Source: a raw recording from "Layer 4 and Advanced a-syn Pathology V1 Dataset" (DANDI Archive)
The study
Alpha-synuclein preformed fibrils, which seed Lewy-like aggregates, were injected into mouse primary visual cortex (V1). Neuronal calcium was then imaged there in vivo, in layer 4 at 3-6 months after injection and in another mouse line at a later stage.

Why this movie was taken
It is one of many recordings in the collection, not chosen for what it shows: a spontaneous activity run in live Scnn1a-Cre:GCaMP8s mouse 1158, 3 months after injection. The file does not say whether this mouse received fibrils or was a control. Two-photon imaging; GCaMP8s, mainly in layer 4 excitatory neurons, brightens when they fire and does not label aggregates. Left: fluorescence, fixed contrast. Right: same field, dF/F above each pixel's 30th percentile in this clip, black 0% to white +78%; decreases are not shown. Fine speckle is noise; embossed edges are tissue motion. The clip covers 59.6 s of a longer run (raw frames 1733-2332 of 3000, 10 Hz), 4 averaged per frame, 0.4 s apart, so fast events are blurred. Frames were rigidly aligned and smoothed; bleaching was not corrected. Scale not recorded; the picture may be rotated or mirrored.

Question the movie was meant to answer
During a spontaneous run, which cells in this field change in calcium signal, if any, when, and are changes isolated or shared?

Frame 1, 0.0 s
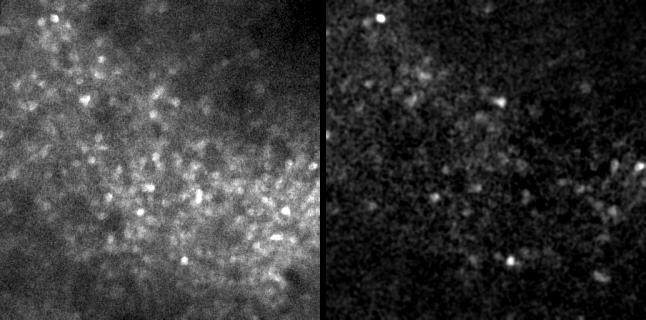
Layer 4 excitatory neurons of mouse V1 are the main cells imaged here. In other work, these neurons take visual input from the thalamus, excite one another locally, and pass signals to layers 2/3, while inhibitory interneurons, which should be unlabelled here, limit their firing. When a neuron spikes, calcium enters through voltage-gated channels and binds GCaMP8s, which brightens and then fades as calcium is pumped out. Spontaneous runs probe the circuit's own activity, including shifts with arousal. Fibril-seeded alpha-synuclein could disturb that activity, but this mouse's treatment is unknown and aggregates are not labelled.

The labelled somata lie in a dense diagonal band with sparser tissue on both sides, perhaps because the imaging plane cuts layer 4 obliquely or expression is uneven. Activity is sparse now: a few widely separated neurons stand far above their own baselines, including one near the band's lower margin and one at its far end, while others, some clustered, are weakly raised. Most cells stay near baseline, and several of the brightest somata barely register in dF/F, so their brightness probably reflects indicator level or resting calcium rather than a current transient. One frame cannot show whether the raised cells are rising or decaying, or share an input.

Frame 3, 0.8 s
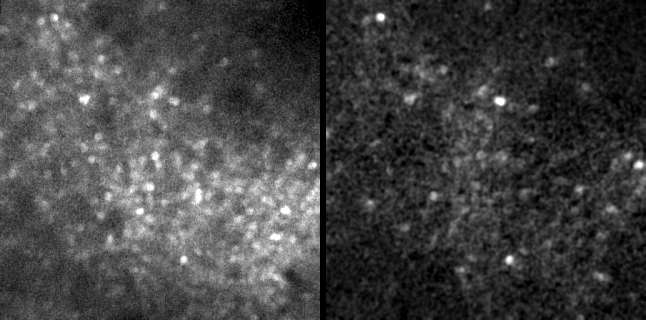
The already active neurons stay active while a weak, diffuse rise spreads through the tissue between them. One soma on the upper side of the band climbs in both steps over 0.8 s, so it is probably still firing and adding calcium faster than it can clear it. The neurons at the band's far end and lower margin stay high, which suggests continued spiking or slow decay. A few others, such as one in the mid-band, fade slightly as separate cells become faintly raised, so the cells do not share one time course.

The diffuse rise is strongest through the middle of the band and does not outline individual somata. It is probably calcium in the dense mesh of dendrites and local axons, perhaps driven by a weak shared input or a change in arousal. Resting somata keep their pattern and contrast as it builds, so a change in focal depth is an unlikely cause. Shared activity in fine processes can thus rise while only a few somata fire strongly, although some contribution from image brightness cannot be excluded.

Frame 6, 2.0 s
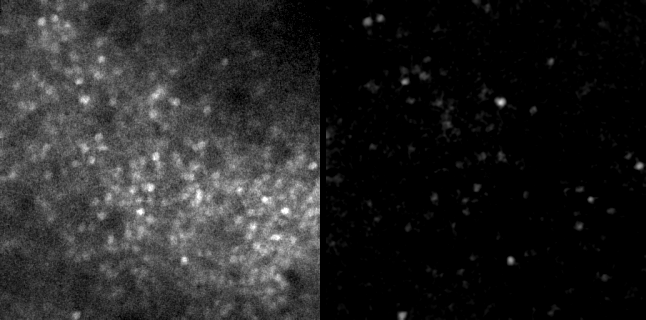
Layer 4 activity remains sparse and staggered, with some neurons becoming active as others recover. By 1.6 s, one soma beside an already active neuron at the band's sparser end has risen, as has another a little further along the band. Both are still raised at 2.0 s, so each probably fired a short burst. The neuron at the lower margin and a bright soma nearby in the upper band were already fading by 1.6 s, which fits calcium clearance after spiking slows. The strongly active neuron on the band's upper side stays high, probably sustained by further spikes. A soma also appears at the field edge beyond the band's lower margin, but tissue shift could have brought it into view.

The haze vanishes between 1.6 and 2.0 s, even from cell-poor tissue, as tissue fluorescence falls by about 13%. Resting somata stay sharp in an unchanged pattern, so a focus change is unlikely. A shared drop in neuropil calcium fits better: the fall is quick, but jGCaMP8s can lose half its signal in about 0.2 s in fly neurons (PMC10060165). A brightness contribution is not excluded, and the falling haze exaggerates the final somatic dimming.

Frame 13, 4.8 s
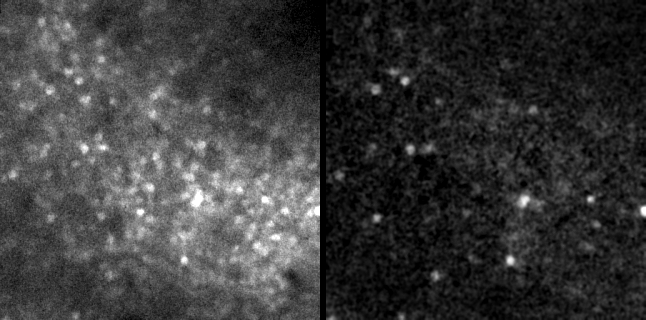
Layer 4 activity passes through a lull and then picks up in a different set of neurons. The strongly active neuron on the band's upper side and the pair at its sparser end fade over about a second, nearly to baseline by 3.2 s, as expected if spiking stopped and calcium was cleared. Between 3.2 and 4.4 s, separate somata rise around the sparser end and along the band. By 4.8 s a mid-band soma and one at the field edge of the dense end have climbed steeply, probably from bursts of spikes. The lower-margin neuron, after dimming, brightens again, so it has probably resumed firing.

These onsets fall within about 1.5 s but are staggered, and most cells stay low. They could share a weak drive, such as rising arousal, or coincide by chance. A haze builds from 4.0 s, reaching even cell-poor tissue. The somata look softer at 4.8 s because the tissue between them fills in, while their own contrast does not fall. That favours rising neuropil calcium over a focus shift, and its return together with the new somatic bursts favours a shared drive.

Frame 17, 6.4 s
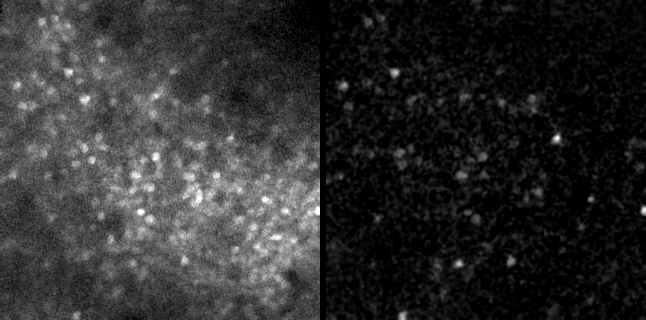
Layer 4 activity passes to a new set of neurons. The mid-band soma fades from 5.2 s and is lost in a diffuse glow by 5.6-6.0 s, so its burst was probably brief. The lower-margin neuron stays high through 5.2 s, then declines over about a second, consistent with calcium clearance after spiking slows.

Meanwhile, an isolated soma on the band's upper margin switches on by 5.6 s and remains strong at 6.4 s, outlasting the fall in haze, so continued spiking is likely. At the sparser end, one neuron climbs as its close neighbour fades, while another peaks near 5.6 s and decays. A soma near the lower-margin neuron rises from 6.0 s. Even neighbours thus follow separate time courses, arguing against one synchronous burst, though a shared weak drive remains possible.

The haze clears from 6.0 to 6.4 s, even in cell-poor tissue, while the pattern of resting somata stays the same. This fits a fall in shared neuropil activity that the strongly active cells do not all follow.

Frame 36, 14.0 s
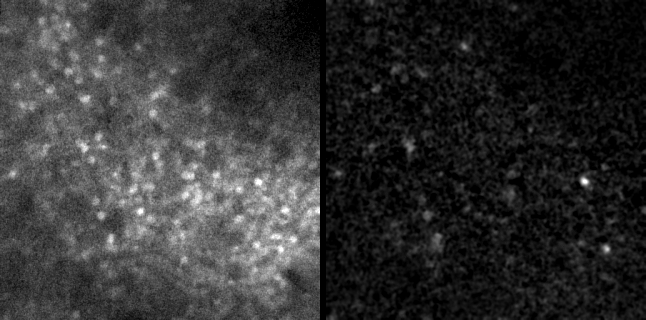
Layer 4 activity moves through another set of neurons, sinks into a lull, then restarts in two cells. The soma on the band's upper margin decays by 8.8 s, while one at the sparser end climbs until about 7.6 s, stays high at 8.8 s and fades by 11.6 s. The field-edge soma of the dense end stays strong through 10.4 s, probably through repeated spiking, then dims. By 10.4 s several neighbouring neurons along the band's lower side have risen together. They may share local excitation or thalamic input, although sampling here is too coarse to order their onsets.

Most of that group has faded by 12.8 s. Because background dF/F is then similar to that at 6.4 s, fewer raised somata suggest a real lull. By 14.0 s two separated neurons in the dense end brighten sharply, probably from new bursts.

Background also falls across the field at 8.8 and 11.6 s, including in cell-poor tissue. Since resting somata keep their pattern, these are probably dips in neuropil calcium. The deepest, at 11.2-12.4 s, coincides with the fewest raised somata, so cell bodies and fine processes seem to quieten together.

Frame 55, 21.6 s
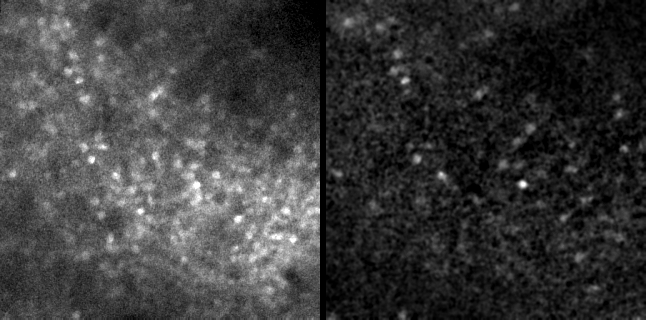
Layer 4 activity shifts to the band's sparser end, then spreads to more cells. Of the two dense-end neurons, one is back near baseline by 15.2 s. The other stays strong to 15.2 s, drops by about half by 16.4 s, partly recovers at 17.6 s and then fades, so it probably kept firing. A sparser-end soma rises beside a weaker neighbour at 15.2 s and is very strong at 16.4 and 17.6 s, probably through sustained spiking. It has dropped by 19.2 s, partly recovers at 20.4 s, then weakens as a close neighbour brightens. The soma at the field edge beyond the lower margin, not the dense-end field-edge cell, is active through 19.2 s before dimming.

From 19.2 s, two mid-band neurons become moderately raised, and one remains so to 21.6 s. By then a separate mid-band soma has brightened sharply, while several cells along the band's upper side are weakly raised. This looser recruitment accompanies a return of the haze, which suggests a weak shared drive. At 16.4 s tissue fluorescence had dropped by about 13% across the field while the strongest soma stayed high. That fits a dip in neuropil activity rather than silencing of every cell.

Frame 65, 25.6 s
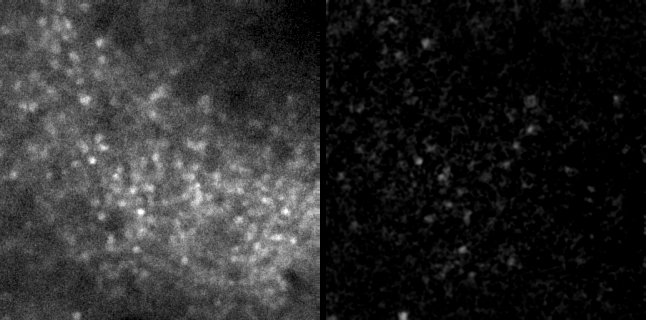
Layer 4 activity concentrates in two neighbouring mid-band neurons whose time courses overlap without matching. One, already raised at 21.6 s, strengthens to a peak around 23.6-24.4 s, probably through renewed spiking. Its neighbour rises by 22.4 s, dips at 23.6 s, then brightens sharply at 24.4 s and stays strong at 24.8 s, which suggests a second, larger burst. A third cell close by fades as they rise, so the overlap could reflect local excitation or a common input acting on selected cells, or simply chance. The separate mid-band soma that was brightest at 21.6 s has lost most of its signal by 22.8 s, as expected when calcium is cleared after a brief burst.

The tissue moves at 25.2 s, smearing somata, and by 25.6 s both neighbours have dropped steeply while dF/F has fallen across the field, including cell-poor tissue. Spiking has probably slowed, with reduced neuropil calcium exaggerating the fall, but the movement leaves the share of each uncertain. The soma at the field edge beyond the lower margin remains raised, arguing against uniform silencing.

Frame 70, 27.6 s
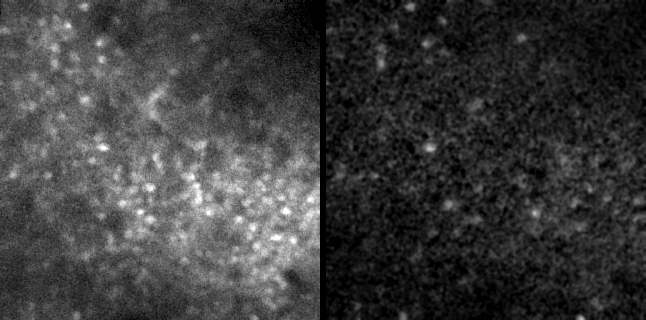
One layer 4 neuron in the dense part of the band fires a brief, isolated burst. Near baseline at 25.6 s, it rises at 26.0 s, peaks at 26.4 s, then fades to a weak remnant by 27.6 s. Most nearby somata stay low, so its burst did not visibly recruit a cluster. The fast rise and slower fall fit a short run of spikes followed by calcium clearance and indicator unbinding.

At the sparser end, two adjacent neurons rise together from 26.4 s, are strongest near 26.8 s and fade by 27.6 s. Common input or mutual excitation could explain this pairing, but so could chance or a small focus change, since new somata also appear at the field edges. By 27.6 s the mid-band neighbour that peaked at 24.4 s stands out again after falling to near baseline, so the same neuron has probably fired a new burst. The soma at the field edge beyond the lower margin weakens.

Tissue motion smears somata at 27.2 s, and the haze that follows, strongest in the dense band, is not yet convincing neuropil activity.

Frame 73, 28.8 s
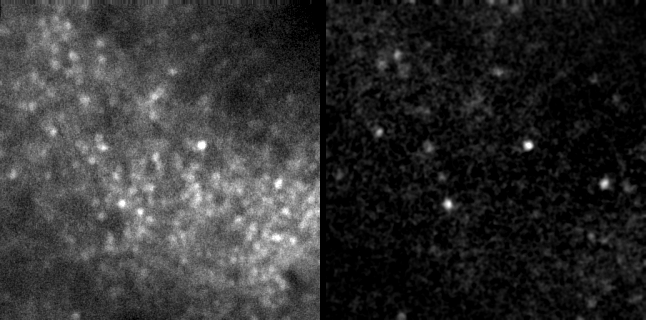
Layer 4 activity picks up in a few widely separated neurons, and their onsets are close but not simultaneous. Between 27.6 and 28.0 s a soma on the band's upper margin jumps from near baseline to very bright, while a lower-side soma that was already weakly raised climbs steeply. Both stay strong to 28.8 s, so they probably fired bursts with some continued spiking. The neuron toward the sparser side peaks near 28.0 s, then fades as calcium is cleared. A dense-end neuron emerges at 28.4 s and strengthens by 28.8 s, while another at the sparser end brightens more modestly.

The dense-end soma that burst at 26.4 s loses its last remnant. Most cells between the active ones stay low, so local spread is not evident. A common input to scattered cells could explain the near-coincidence, as could chance. Background dF/F falls at 28.8 s, including in cell-poor tissue, yet these somata persist, making a focus change an unlikely source of their signals.

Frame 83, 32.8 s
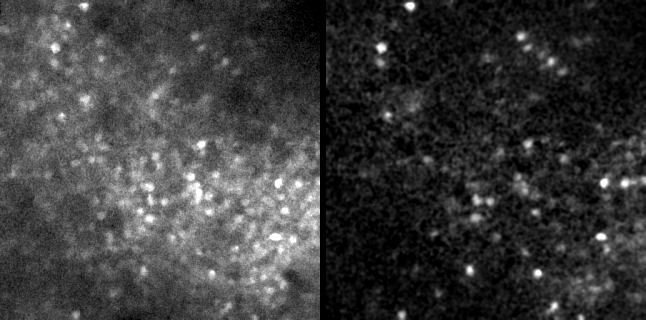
Layer 4 activity becomes much more widespread just after the tissue moves, which could mean that the mouse moved. About six somata stand out from their surroundings at 29.6-30.0 s, but about 25 do by 31.2 s and most of them stay raised. The lower-side soma loses most of its signal by 30.8 s, as expected after a burst, while the upper-margin soma stays strong to 30.8 s and then declines. In the dense end, one neuron brightens by 29.6 s, dims around 31.6-32.0 s and strengthens again at 32.8 s, probably from renewed spiking. Its already active neighbour also regains signal, alongside cells toward the field edge.

A row of somata in the cell-poor tissue above the band joins in. The first emerges at 30.4 s and others by 30.8 s, while another climbs until after 32 s, and all are still raised at 32.8 s. They were faintly visible at rest and their rises differ, so co-activation is likely. The movement may also have shifted the focal plane and brought some cells into better view. A sparser-end neuron that jumps between 32.0 and 32.8 s probably fired a burst. Arousal could both move the brain and recruit neurons.

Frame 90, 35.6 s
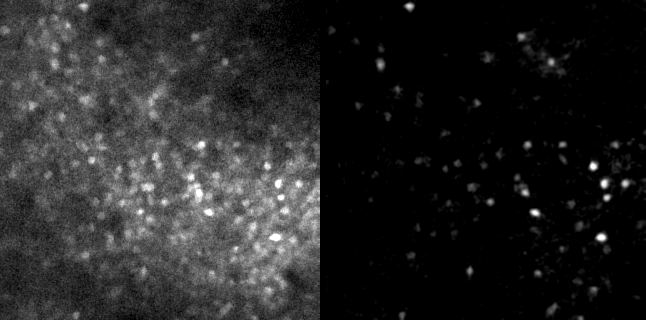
Layer 4 recruitment peaks: about 30-35 somata across the band stand out from their surroundings, with an especially strong build-up among neighbours in the dense end while several earlier bursts decay elsewhere. Two dense-end cells and a third nearby stay strong throughout, probably through repeated spiking. A close neighbour, not raised at 33.6 s, is bright by 34.4 s. Another, only weakly raised at 34.4-34.8 s, jumps at 35.2 s. These staggered onsets are far slower than synaptic delays, so they do not show a direct excitatory chain, but such broad overlap suggests slow shared drive.

In the mid-band, one soma climbs from 32.8 to 33.6 s and stays high, while an adjacent cluster peaks near 33.6 s and then weakens. Two lower-side neurons fade gradually, consistent with calcium clearance. At the sparser end, one of two neighbours dims as the other brightens.

In the row above the band, some somata fade after 34.4 s while two hold their signal, which fits separate activity better than a whole row drifting out of focus. At 35.6 s tissue fluorescence falls by about 14% and roughly a third of the raised somata drop out, but none newly jumps. The dense-end cells persist, so the shared activity collapses without silencing every neuron.

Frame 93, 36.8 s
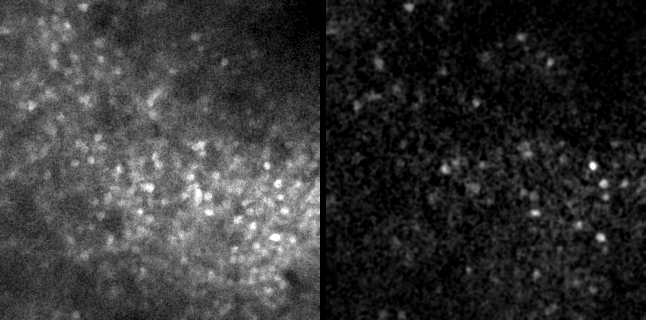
The broad layer 4 activity declines further as a few neurons start new bursts. About 23 somata are still raised at 35.6 s and about 15 by 36.4 s. One strong dense-end neuron stays near its peak to 36.8 s, so it is probably still spiking, while three others nearby and a lower mid-band soma lose signal over about a second, consistent with calcium clearance as firing slows. Many cells thus decline together, at different rates, as the haze stays low. That suggests withdrawal of a shared drive rather than one uniform shut-off.

Against that fall, a mid-band soma climbs from barely raised at 35.6 s to clearly raised at 36.4 s and stays so, and a weak dense-end neuron strengthens by 36.4-36.8 s. Both are probably new bursts. A sparser-end neuron brightens at 36.0 s and has largely faded by 36.4 s, suggesting only a brief burst. The row above the band keeps weakening.

The grainy dF/F rise at 36.8 s extends well outside the band and appears within 0.4 s. Resting somata keep their pattern, so returning neuropil calcium is likelier than a focus change, though few somata have yet joined it.

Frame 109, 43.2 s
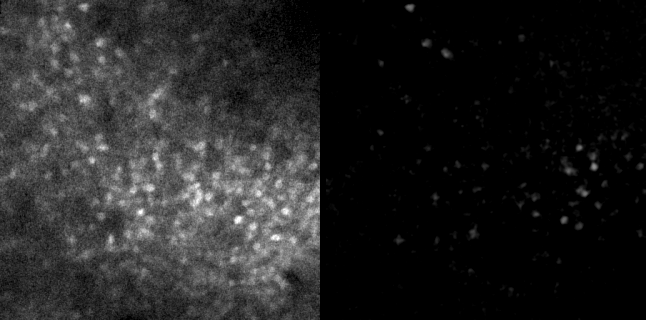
Layer 4 activity broadens again to many neurons along the band, several holding their signal for seconds. At 38.8 s about 27 somata stand out from their surroundings, against about 15 at 36.8 s with a similar background, so recruitment is real. The strong dense-end neuron stays high through 42.0 s, probably through repeated spiking, while another loses most of its signal by 40.0 s. Between them, an adjacent pair climbs from 38.0 s to a peak near 40-41 s, suggesting accumulating bursts or shared input.

A lower-margin soma, bright at 38.0-38.8 s, then decays. At the sparser end, two neighbours rise together by 38.8 s and fade as a third peaks around 40.0-41.2 s. Overlapping but unequal courses fit slow shared drive, perhaps arousal, better than one synchronous burst.

Between 42.8 and 43.2 s tissue fluorescence falls by about 14%, even in cell-poor tissue, and the raised somata drop from about 18 to 5. The pattern of resting somata is unchanged, so this looks like a shared fall in activity, not a focus shift. A sparser-end soma first stands out at 42.8 s and is already weaker at 43.2 s, so it probably fired a brief burst.

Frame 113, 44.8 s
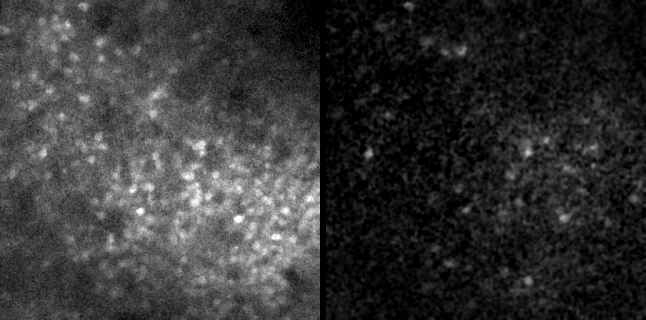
Layer 4 activity passes from the residual dense-end signals to a few scattered neurons. Most dense-end cells weaken through 44.0 s, as expected when calcium is cleared, although the falling field-wide background exaggerates this. The sparser-end trio also fades by then, including the recent arrival, so any burst there was probably short.

Against that decline, a soma near the upper edge of the dense band emerges by 43.6 s, persists at 44.0 s and is much stronger by 44.8 s, probably through further spiking. A distant soma on the lower side of the sparser half switches on between 44.0 and 44.4 s and stays raised, consistent with a fresh burst. Their different rise times and wide separation give little evidence of local spread.

At 44.8 s dF/F jumps even in cell-poor tissue while resting somata keep their pattern. Neuropil calcium has therefore probably risen again. The haze lifts every soma's signal, so a lower-margin soma and another at the sparser end that first appear then are only provisional onsets.

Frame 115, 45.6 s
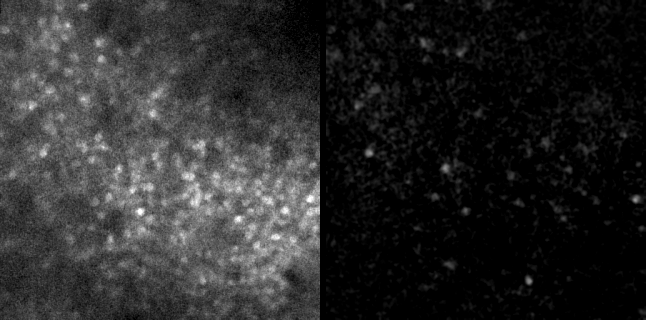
A few layer 4 neurons keep or start separate bursts while most dense-end signals drop away. The lower-margin soma, only a provisional onset at 44.8 s, peaks at 45.2 s and stays raised at 45.6 s despite a falling background, so it probably did fire. The distant soma on the lower side of the sparser half also persists, suggesting continued spiking. A field-edge neuron in the dense end strengthens steadily, and a mid-band soma brightens sharply by 45.6 s, probably from new bursts. These cells are far apart and their timing differs, so local spread is not evident.

The soma near the dense band's upper edge loses most of its signal by 45.2 s. Its excess over the surrounding tissue halves too, so falling haze is not the whole cause; its last burst was probably short and calcium is being cleared. The sparser-end soma also fades, so its onset remains uncertain.

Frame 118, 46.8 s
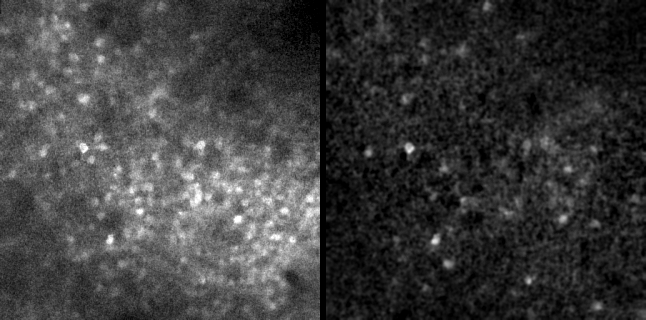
Two widely separated layer 4 neurons start new bursts as several earlier ones subside. In the sparser half, a soma not far from the still-raised lower-side cell climbs through every step, from near baseline at 45.6 s to the strongest signal in the field at 46.8 s, so it is probably firing repeatedly and adding calcium faster than it clears. A soma on the lower side of the mid-band emerges at 46.4 s and brightens sharply by 46.8 s. Its weakly raised neighbour also gains, but much less, so local recruitment is not shown.

The mid-band soma peaks at 46.0 s and then fades even as the background rises, consistent with calcium clearance. The field-edge neuron in the dense end weakens too, and the lower-margin soma stays below its earlier level.

From 46.4 s dF/F rises even in cell-poor tissue, and the number of raised somata goes from about four to eleven by 46.8 s. Resting somata keep their pattern, so a weak shared drive to neuropil and scattered cells is likelier than a focus change. The extra dense-end somata at 46.8 s remain provisional.

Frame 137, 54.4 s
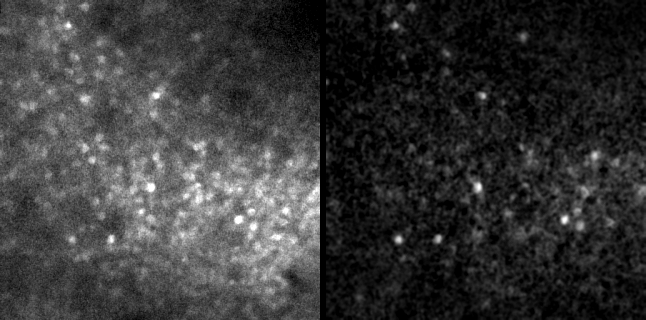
A few layer 4 neurons fire for seconds, then activity passes to other cells. The sparser-half neuron that was strongest at 46.8 s stays very bright through 50.4 s, probably through repeated spiking, then decays to near baseline by 54.4 s. A dense-end soma, only provisional at 46.8 s, is very bright by 48.0 s, so it did fire. It fades to a low near 51.6 s, then fluctuates and is bright again at 54.4 s, suggesting renewed spiking, although returning haze adds to the last rise.

The lower mid-band soma is strongest around 48.0-49.2 s and then fluctuates. Another soma along the lower edge switches on between 50.4 and 52.0 s and stays strong at 53.2 s as the first dims, so their firing overlaps without being locked together. Several sparser-end somata are jointly raised at 52.0 s, which could reflect shared input. About 10-15 somata stand out from their surroundings through most of this interval, while the haze stays moderately high, so a weak shared drive probably persists.

An upper-margin neuron is active by 53.2 s and a mid-band neuron by 54.4 s, probably from new bursts. Haze also returns to the dense end at 54.4 s, so weaker somata there remain uncertain.

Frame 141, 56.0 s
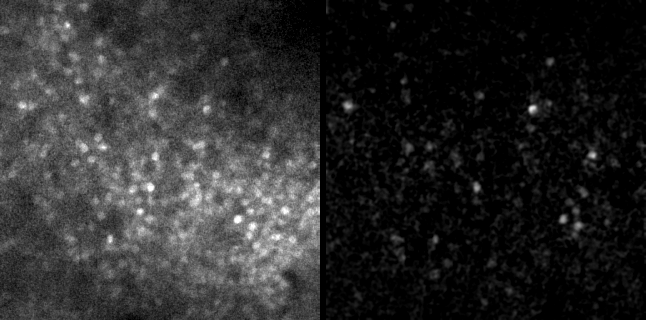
Layer 4 activity gathers briefly in a few dense-end neurons while cells along the lower margin decline. Between 54.4 and 54.8 s, two dense-end somata brighten, one beside the already active neuron and one on the band's upper side. The upper one peaks near 55.2 s, and both stay strong to 55.6 s, consistent with bursts of several spikes. The mid-band soma holds its signal through 55.2 s and then declines. These overlapping courses could reflect shared drive to this patch, or chance. The two lower-margin neurons weaken from 54.8 s even as haze rises, but remain moderately raised to 55.6 s and fade by 56.0 s, as expected when spiking slows and calcium is cleared.

A soma in the cell-poor tissue emerges by 55.2 s and persists weakly. At 56.0 s two more, far apart, appear abruptly above the band and near the sparser-end field edge. They stand out against a field-wide dF/F fall, so fresh bursts are likely; resting somata keep their pattern, so a focus shift is a less likely source. The field-wide fall, probably less neuropil calcium, exaggerates the dense-end fading.

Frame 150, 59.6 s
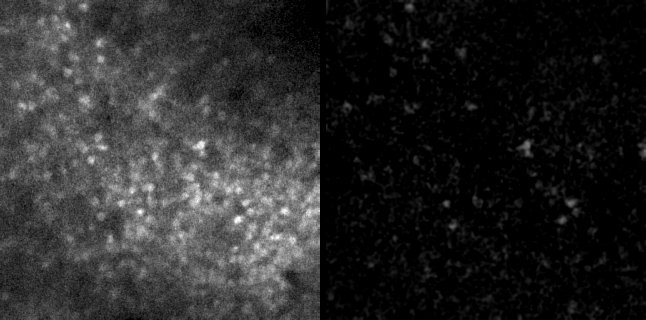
Layer 4 activity ends the clip sparse and staggered, and quieter than it began. The two neurons that appeared abruptly at 56.0 s persist through 56.8 s and then fade at different rates: the sparser-end cell is almost gone by 58.4 s, while the one above the band is lost by 59.2 s despite rising haze. Their unequal decays favour separate bursts over a single focus shift.

A lower-margin pair rises together by 56.8 s and weakens by 57.6 s, when a soma on the band's upper side and another in the mid-band brighten. The upper one outlasts the field-wide dF/F collapse at 58.4 s and stays raised to 59.6 s, so continued spiking is likely. Its signal then spreads beyond one soma, perhaps through an adjacent cell or defocus. In the dense end, one neuron stays raised as a neighbour emerges by 59.2 s.

Across the clip, strong changes are mostly cell-specific, but a shared rhythm runs beneath them. The diffuse tissue signal rises and falls across the whole field, and somata as a group tend to rise with it, most clearly at about 31-35 and 37-43 s. No burst is locked in time across all cells, and fibril effects cannot be judged.

